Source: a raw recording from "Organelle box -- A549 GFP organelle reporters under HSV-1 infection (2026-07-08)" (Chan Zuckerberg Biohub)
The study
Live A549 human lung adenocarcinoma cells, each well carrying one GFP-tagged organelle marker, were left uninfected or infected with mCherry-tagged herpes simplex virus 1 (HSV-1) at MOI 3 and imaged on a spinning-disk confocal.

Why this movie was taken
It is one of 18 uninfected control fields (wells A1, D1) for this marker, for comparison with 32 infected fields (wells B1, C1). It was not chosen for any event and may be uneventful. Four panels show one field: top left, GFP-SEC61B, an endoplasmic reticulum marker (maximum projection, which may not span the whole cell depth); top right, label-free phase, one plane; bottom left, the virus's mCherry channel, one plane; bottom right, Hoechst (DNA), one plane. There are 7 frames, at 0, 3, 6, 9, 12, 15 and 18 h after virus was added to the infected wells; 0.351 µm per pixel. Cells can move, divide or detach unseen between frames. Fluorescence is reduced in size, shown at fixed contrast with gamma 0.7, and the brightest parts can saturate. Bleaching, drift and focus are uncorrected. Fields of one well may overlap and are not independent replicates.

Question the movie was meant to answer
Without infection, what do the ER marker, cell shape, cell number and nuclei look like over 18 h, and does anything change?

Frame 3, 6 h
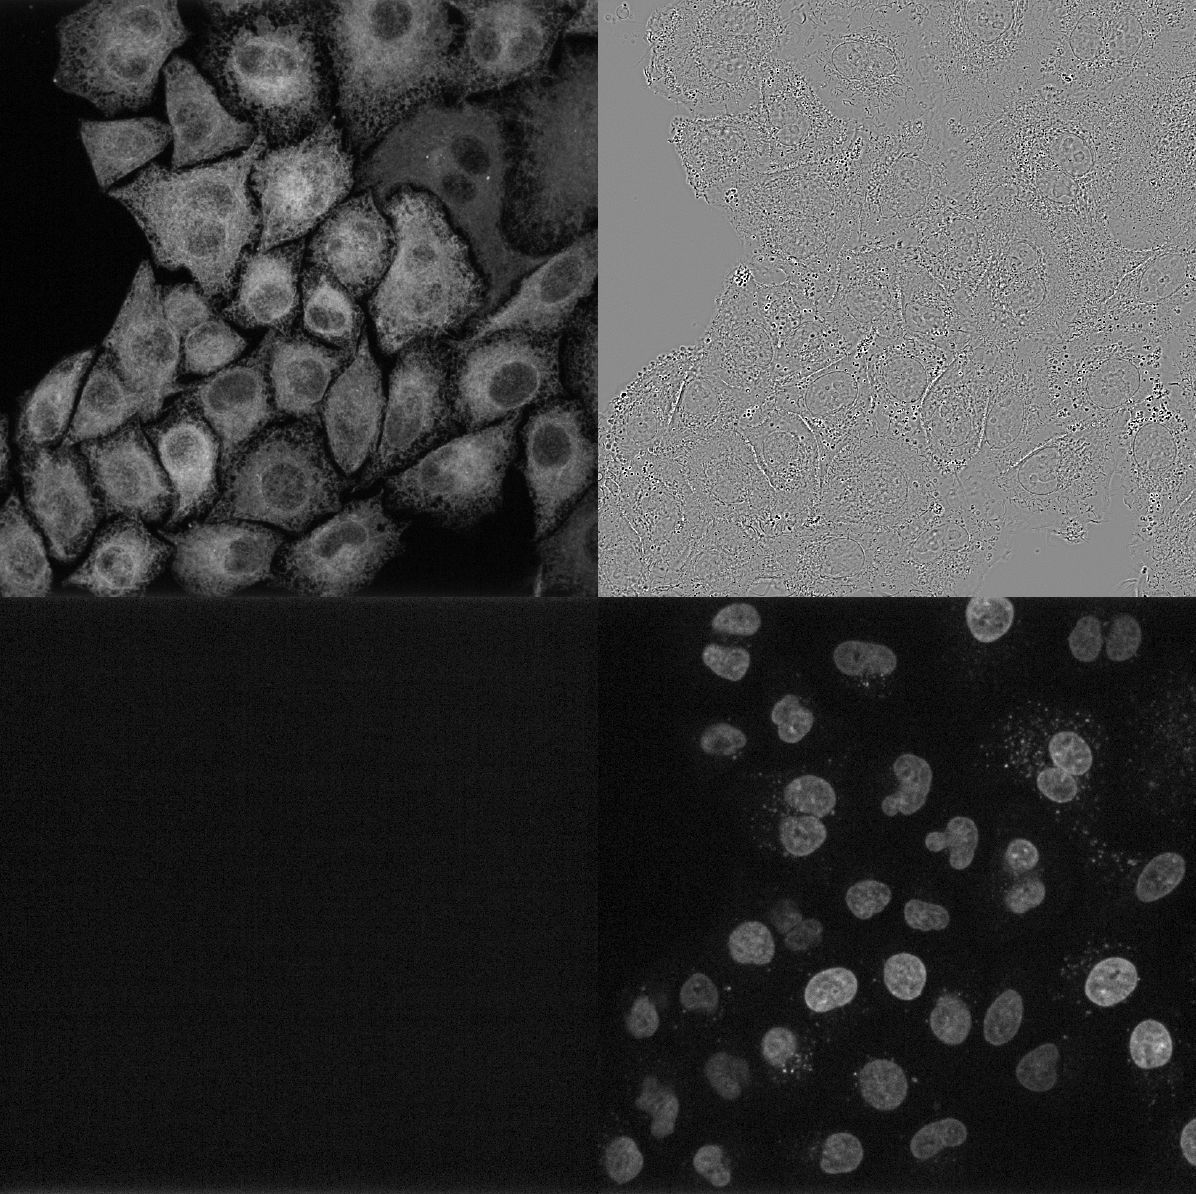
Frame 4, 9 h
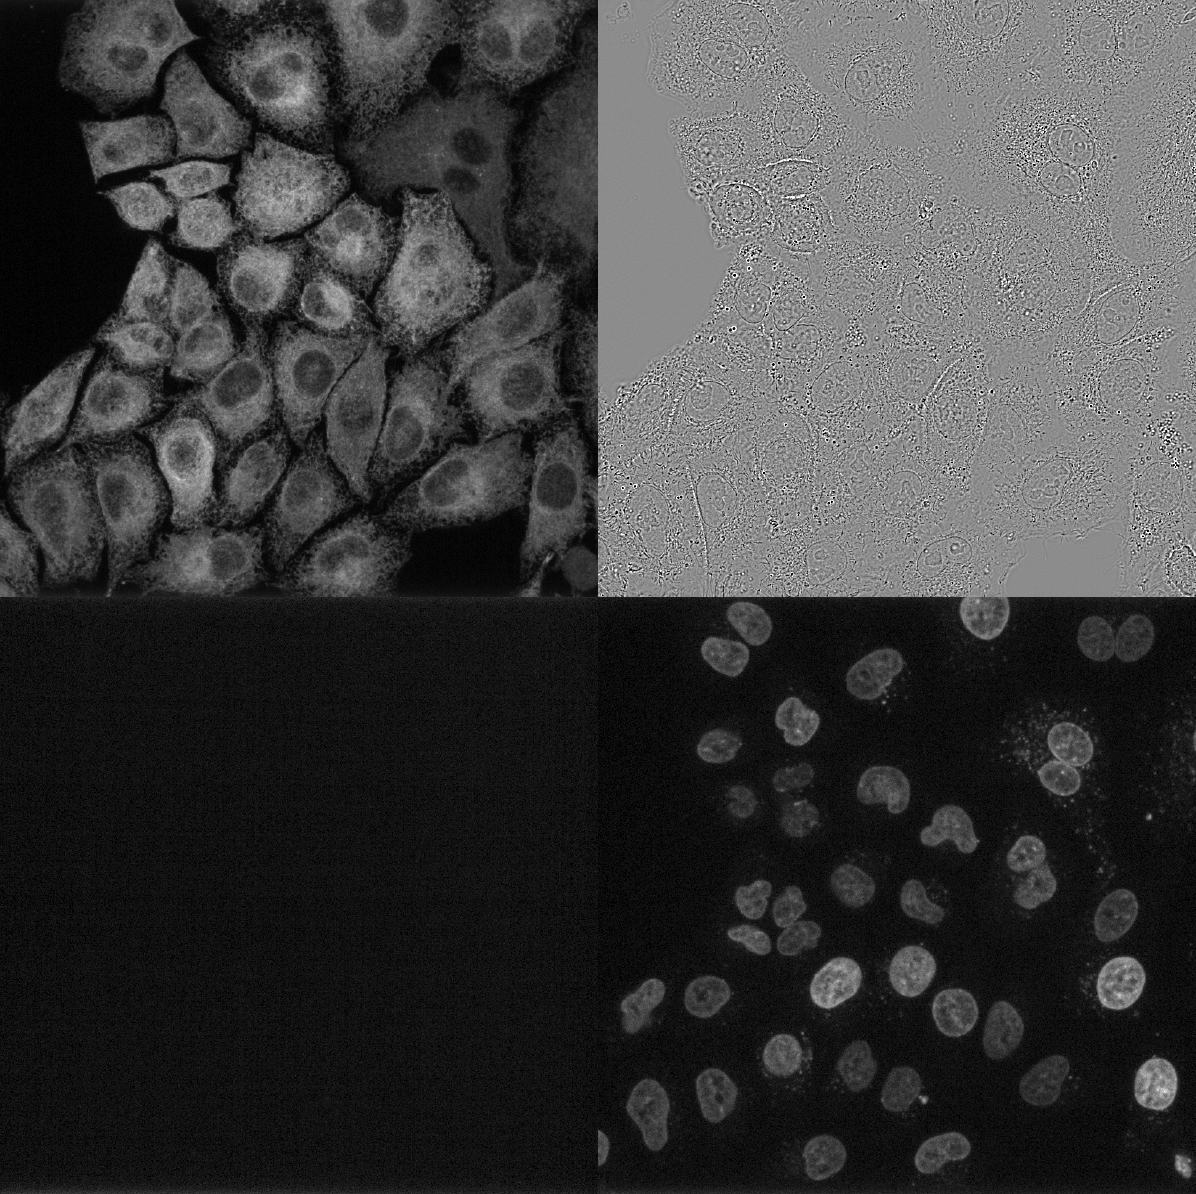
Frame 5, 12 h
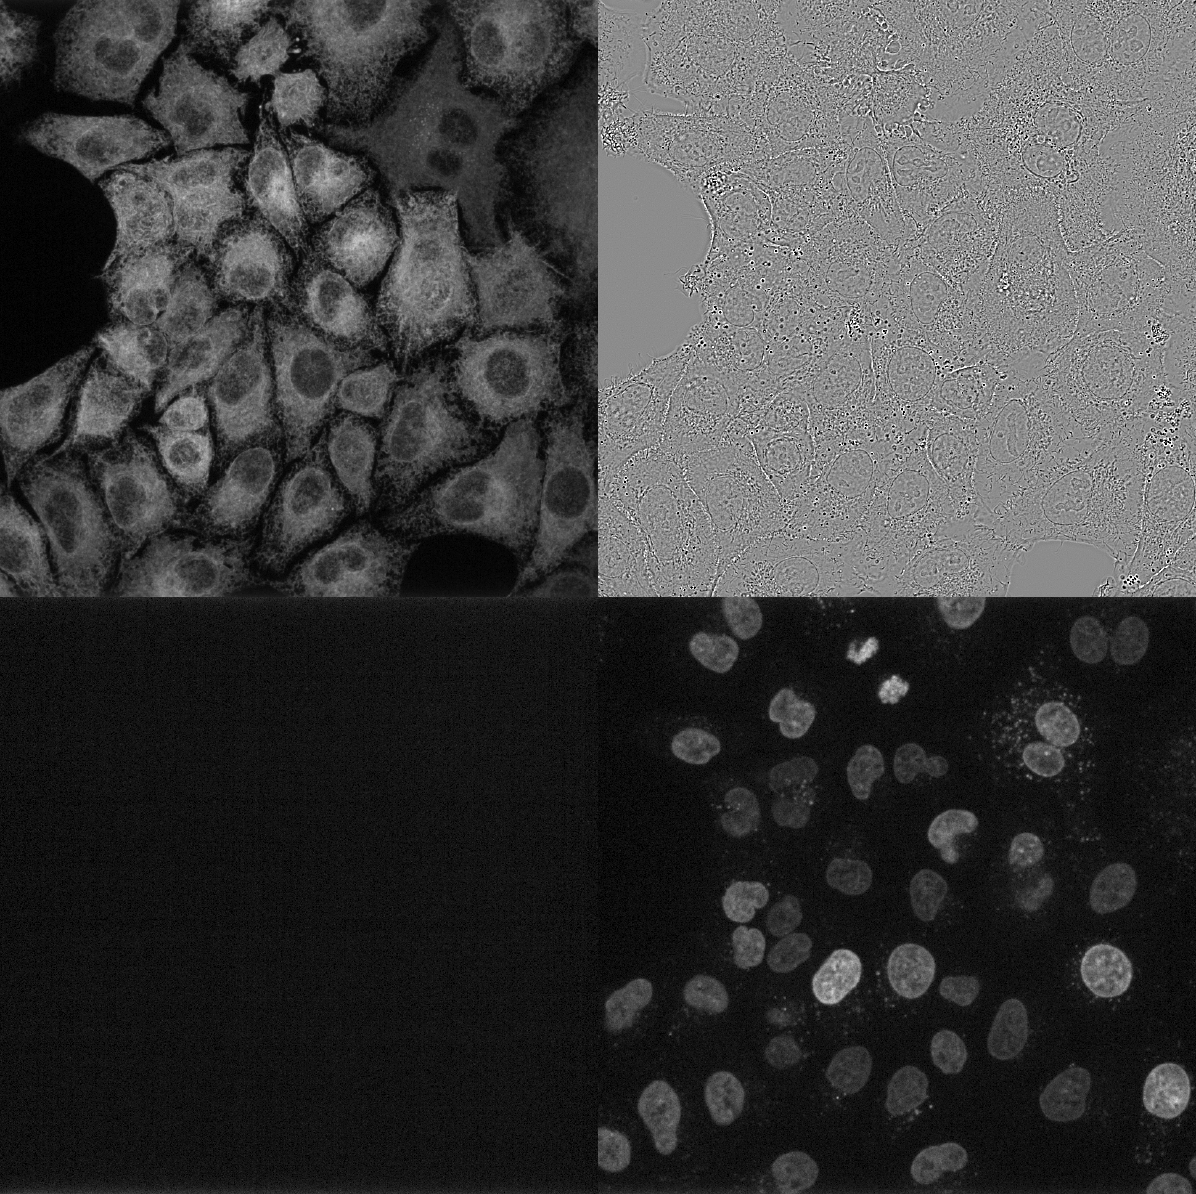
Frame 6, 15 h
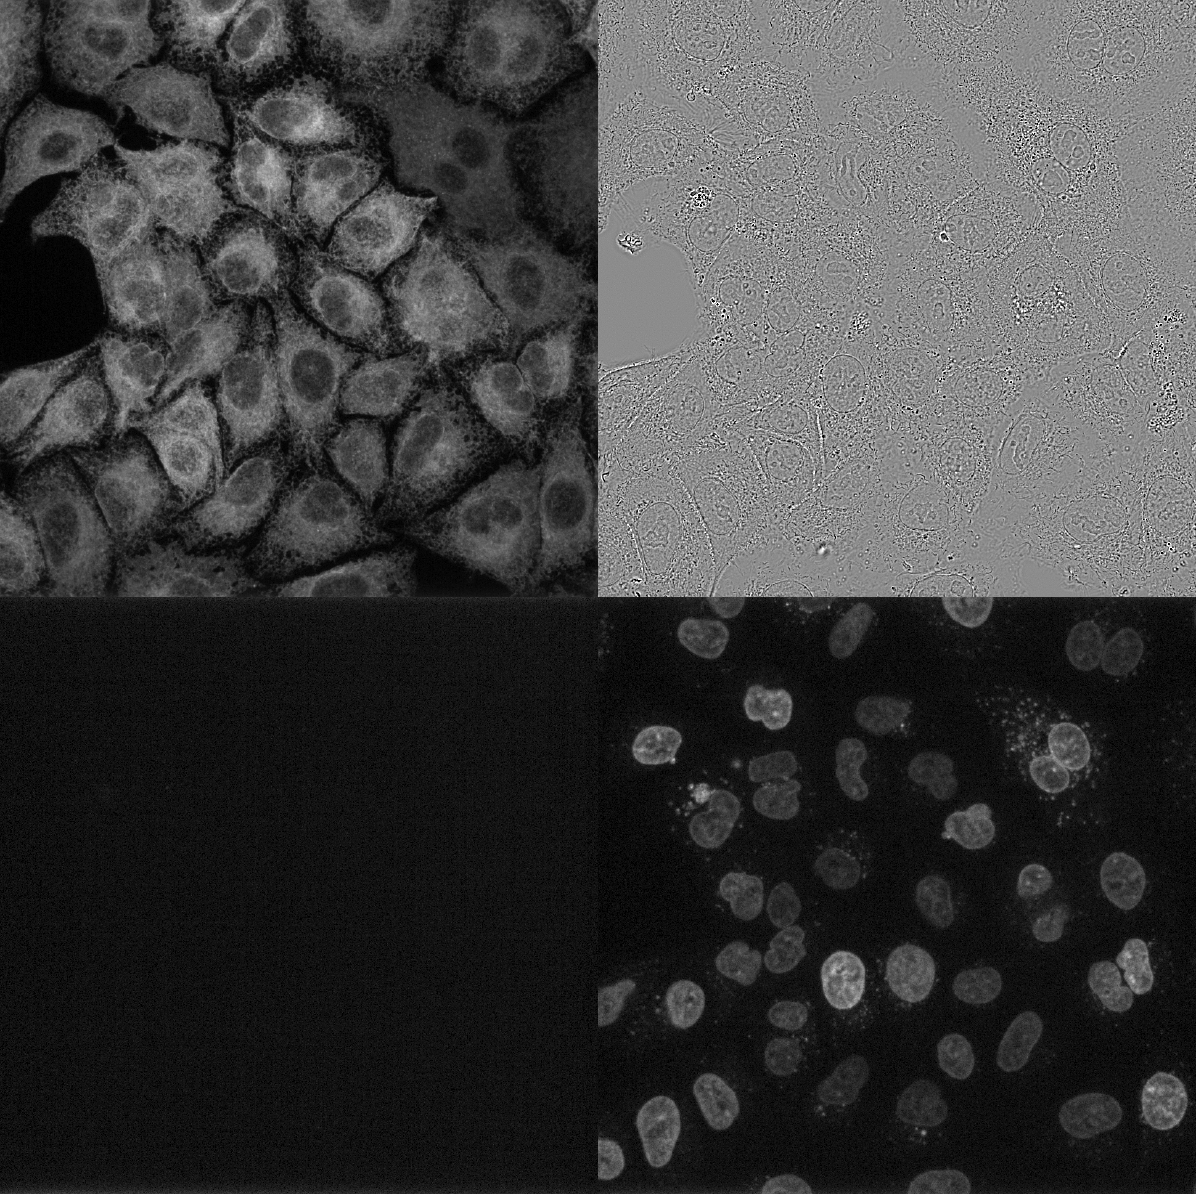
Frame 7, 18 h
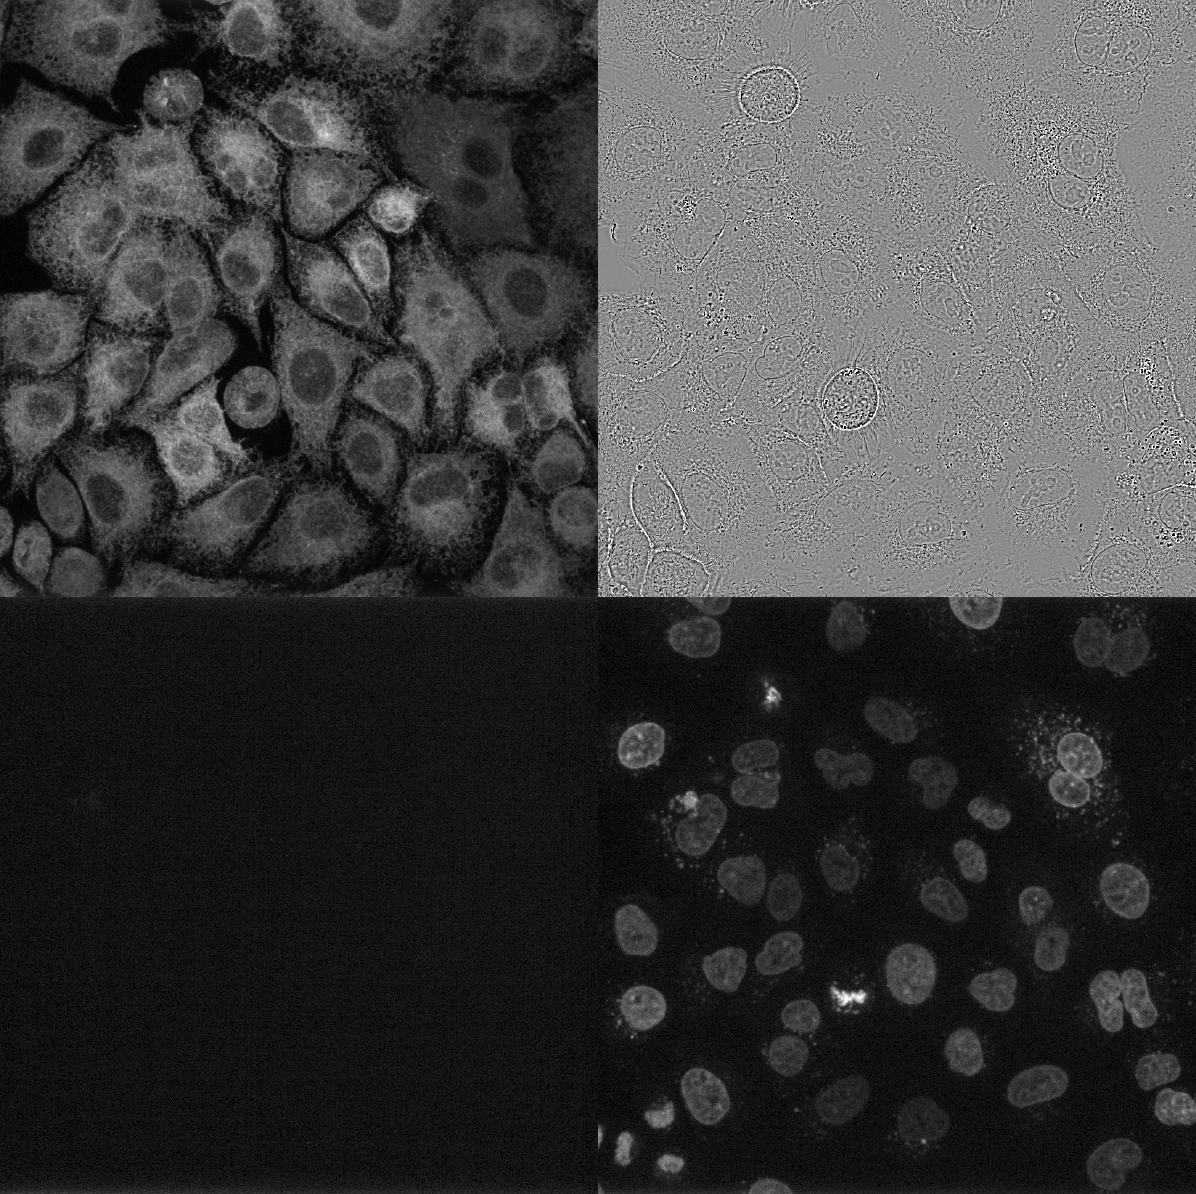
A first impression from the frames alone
A binucleate cell probably divides three ways, and two of the three products then become one binucleate cell. Seen: one broad ER territory with two nuclei at 6 h is replaced by three small one-nucleus cells at 9 h. A dark seam separates two of them at 9 h, but from 12 to 18 h their two nuclei share one ER outline with no boundary, while other sister pairs keep a seam. Known: binucleate cells can carry extra centrosomes, and multipolar divisions often fail cytokinesis. Inference: a binucleate cell could produce another binucleate cell plus a mononucleate sister in a single division, so the state could pass on without virus. Two overlapping cells, of which one divided, followed by overlap of the daughters, remain possible.

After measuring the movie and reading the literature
Two-nucleus cell splits three ways, then partly rejoins
In one uninfected lung cancer culture, one cell with two nuclei appears to divide into three, and two of the three products then seem to merge back into one two-nucleus cell, an outcome of abnormal division that has been filmed before in other cells.

What cannot be tested comes first: there is no membrane, spindle or centrosome marker, no frame between 6 and 9 h, and one Hoechst plane. Tripolarity, ploidy and membrane continuity are therefore inferred, from one event.

At the edge of an uninfected A549 island a broad cell holds two similar nuclei for at least six hours, with no ER seam at 0, 3 and 6 h (0.93, 0.84, 0.90). At 9 h three compact, rounded bodies with small dim nuclei occupy the same ground. All three look freshly divided, which argues against an undivided bystander, and the neighbours are still there. No fourth nucleus-sized object appears at 9 or 12 h in the plane filmed.

A dark seam separates the two right-hand bodies at 9 h (0.31). From 12 h it is gone (0.99, 0.86, 0.96), while the third product keeps an edge (0.48-0.60). None of 6 two-product sister pairs that I followed lost its seam (last values 0.04-0.76), though some were followed briefly and one uncertainly.

Several measurements go against a firm reading. Of 43 close nucleus pairs in the field, 58% show no strong valley; a stable two-nucleus cell scores 0.63-0.83; one newborn pair read 0.80 before separating; and best-path ER connection fails to tell sisters apart. The maximum projection could hide a boundary between stacked daughters, so it could mimic the merging step, but not the appearance of three bodies.

One of 5 other movies has a related event. In A_1_2 a two-nucleus cell becomes four bodies, after which three nuclei share one ER territory and the fourth is separate. The exact three-product form was seen in 0 of 5. At least four other apparent two-nucleus cells did not visibly divide. The infected fields are a poor test.

The best explanation, about 70%, is multipolar mitosis of a binucleate cell with failed or regressed cytokinesis between two products. Overlap of mothers, a hidden fourth product and overlap of daughters share the rest. Extra centrosomes and inheritance of the state are untested; no second generation was seen.

The biology is known. The nearest paper opened, PMC4891019, describes a multinucleated RPE-1 cell making three cells that end as two, and PMC3071733 reports two of three daughters fusing in lung cancer cells, both with chrysotile. Spontaneous tripolar mitosis with polyploid progeny is reported in untreated MCF10A (PMC13325660). What is left is an apparent example in untreated A549, useful as a warning that multinucleate cells in infected wells need not be virus-made. The record does not mention it.

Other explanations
1) Two overlapping mononucleate mothers, one dividing: about 7%. For: ER cannot resolve membranes. Against: all three 9 h bodies are small, rounded and dim; no seam at 0, 3, 6 h. 2) Four products (two mothers or a tetrapolar cell), one lost or hidden: about 10%. For: A_1_2 gave four; the third nucleus is later large and bilobed; a bright Hoechst cluster appears beside it at 15-18 h. Against: three ER bodies only; no fourth nucleus-sized Hoechst object at 9 or 12 h, though a single plane can miss one. 3) Three products, but the two later nuclei are in separate flat overlapping daughters: about 12%. For: the seam test is weak (58% of close pairs read no strong valley; one sister pair read 0.80 at birth). Against: one outline in three frames, 0 of 6 sister pairs lose the seam. 4) Migrated third cell: about 1%; neighbours stay in place. 5) Fusion after full separation: a sub-version of the main explanation, not separable at 3 h.
Projection, averaging, excerpting: the ER maximum projection could hide a boundary between stacked daughters or merge two mothers, so it could produce the merging step (rival 3) or the single mother (rival 1). It cannot turn one cell into three. The single Hoechst plane could hide a fourth nucleus. Gaussian smoothing and 21-line medians could blunt a thin seam, but the same settings detect seams at 9 h and in controls. The 3 h excerpt hides mitosis.

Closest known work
PMC4891019 (passages opened), nearest. Caption of Fig 3F: a multinucleated RPE-1 cell enters multipolar mitosis, divides into 3 cells that fuse, giving 2 daughters. Same sequence; differs in cell line and chrysotile treatment. PMC3071733 (passages opened): HK2 lung cancer cells, two of three tripolar daughters fuse; the merged daughter is said to have more than one centrosome and divide multipolarly again, so the passing-on idea is in print; chrysotile-treated. PMC13325660 (passages opened): spontaneous tripolar mitosis in untreated MCF10A at about 1-2%, polyploid progeny attributed to cytokinesis failure; different cell line. PMC5355243 (passages opened): binucleate bronchial cells dividing three ways, filmed with FISH. PMC6721694 (passages opened): heat stress; cites 97% of binuclear HeLa cells forming tri- or tetrapolar spindles. PMC2289843 (passages opened): segregation in multipolar mitosis. What is left as new: only an apparent instance in untreated A549 with an ER marker.

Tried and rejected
Integrated Hoechst as ploidy: rejected; one plane, newborn nuclei partly out of plane, field median falls from 685k at 3 h to 344k at 18 h. Best-path ER bottleneck: rejected; control sisters and the third product also exceed 1. ER valley as stand-alone proof of shared cytoplasm: rejected on its distribution. First footprint test failed by merging neighbours; repeated with a seeded watershed, approximate only. Hoechst cluster as a lost fourth nucleus: not measurable before 15 h at the traced position. GFP-dim cells in D_1_0 as a repeat: rejected, they fit ordinary division of neighbours. Bright Hoechst specks facing the seam at 9 h as a chromatin bridge: rejected, such specks are common.

